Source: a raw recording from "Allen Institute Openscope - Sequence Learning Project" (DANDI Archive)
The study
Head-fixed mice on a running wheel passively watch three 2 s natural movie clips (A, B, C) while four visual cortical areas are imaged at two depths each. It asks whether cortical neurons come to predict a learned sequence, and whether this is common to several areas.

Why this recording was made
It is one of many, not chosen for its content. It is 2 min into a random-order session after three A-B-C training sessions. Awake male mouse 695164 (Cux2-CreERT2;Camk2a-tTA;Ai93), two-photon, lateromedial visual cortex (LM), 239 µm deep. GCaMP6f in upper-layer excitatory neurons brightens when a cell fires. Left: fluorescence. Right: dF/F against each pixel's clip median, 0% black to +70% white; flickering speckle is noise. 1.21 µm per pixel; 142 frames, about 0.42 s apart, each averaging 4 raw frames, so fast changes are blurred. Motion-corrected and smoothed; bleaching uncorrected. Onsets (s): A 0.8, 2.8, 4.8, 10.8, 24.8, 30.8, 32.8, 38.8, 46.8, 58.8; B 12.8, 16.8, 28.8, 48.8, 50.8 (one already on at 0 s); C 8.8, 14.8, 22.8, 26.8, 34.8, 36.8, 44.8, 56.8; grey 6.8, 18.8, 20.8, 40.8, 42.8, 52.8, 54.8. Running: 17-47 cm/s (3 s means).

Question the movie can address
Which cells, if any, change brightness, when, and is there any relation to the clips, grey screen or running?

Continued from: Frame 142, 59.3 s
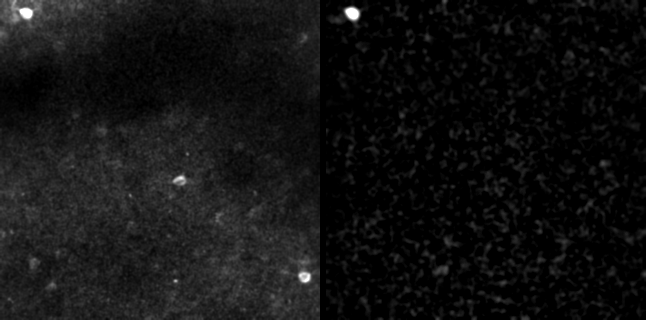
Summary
Layer 2/3 excitatory neurons of LM fire sparsely here. Spikes admit calcium, GCaMP6f brightens, and pumps then clear it, so each bout appears as a brief flash, sometimes filling dendrites, while most visible somata stay near baseline. Clip C organises the strongest activity, in the same order in all eight presentations. An early neuron flashes at about 0.5-0.8 s, usually with a far-margin neuron, a dendrite-filling neuron follows at about 0.8-1.3 s, and a corner neuron lights 1.8-2.1 s after C began and decays into the next clip. Clip A also has followers. A dim neuron inside the dark band brightens 0.5-1.0 s into eight of nine As, and one at the band's edge does so around the end of all nine. The lone neuron fires strongly 1.3-1.7 s into five of nine (2.5, 12.2, 32.4, 34.5, 40.4 s). The field is often almost dark between these phases, as at 16.4 s. A large arbor late in B (52.2 s) fired once. Grey periods were mostly quiet.

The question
The movie answers this largely for C and A. The dendrite-filling neuron bursts in every C (9.7, 16.0, 24.0, 27.8, 35.8, 37.9, 45.9, 58.1 s) after grey, A, B or C. The corner neuron follows every C whatever clip comes next. Its calcium rises within about 0.1 s of C's end, so C's closing passage and its end cannot be firmly separated. The two dim A cells were silent at these phases of B, C and grey, while the lone neuron skipped some As and sometimes lit elsewhere. I found no reliable B cell. Grey evoked no strong response; one mid-field cell rose weakly in some grey periods. Running, in 3 s means, did not correlate with overall activity (19 bins, rho -0.19, p 0.45), but the mouse ran throughout, so its influence remains open. In a shallower plane of the same session, one neuron fired late in all four Bs, including one while the mouse stood still, and elsewhere in mouse visual cortex movie tuning persists during immobility (PMC10619982). One minute in one plane of LM cannot test learned prediction or compare areas.

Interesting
1. The early neuron answers every C, but more strongly after grey (about 70-150%) than after a clip (about 30-50%; four trials each, p 0.03). The dendrite-filling neuron shows no such difference. Grey may relieve adaptation or surround the clip with less inhibition. Confidence is moderate: samples 0.4 s apart can miss a peak, but pairs at matched phase (15.6 against 23.6 s, 37.4 against 45.4 s) agree. Test: sort its responses across the session by preceding stimulus.

2. The corner neuron fires around the end of C, the last element of the trained sequence. It could encode a closing visual feature, the clip's offset, or a learned sequence end. The band-edge neuron marks the end of A in a similar way, so clip endings in general, or their images, need no sequence learning to matter. The timing is well supported; the learned reading is speculation. Test: C followed by grey, C truncated or reversed, and recordings before training.

3. Dendritic calcium fades before somatic calcium in the dendrite-filling neuron (15.6-16.4, 57.6-58.1 s) and the corner neuron (58.9-59.3 s), and one arbor filled far along a thin branch at 52.2 s. Back-propagating bursts with faster clearance in thin processes are probable; dendritic spikes are possible. Confidence is moderate, because noise hides weak dendrites and depth can shift. Test: faster imaging at several depths, with somatic recording.

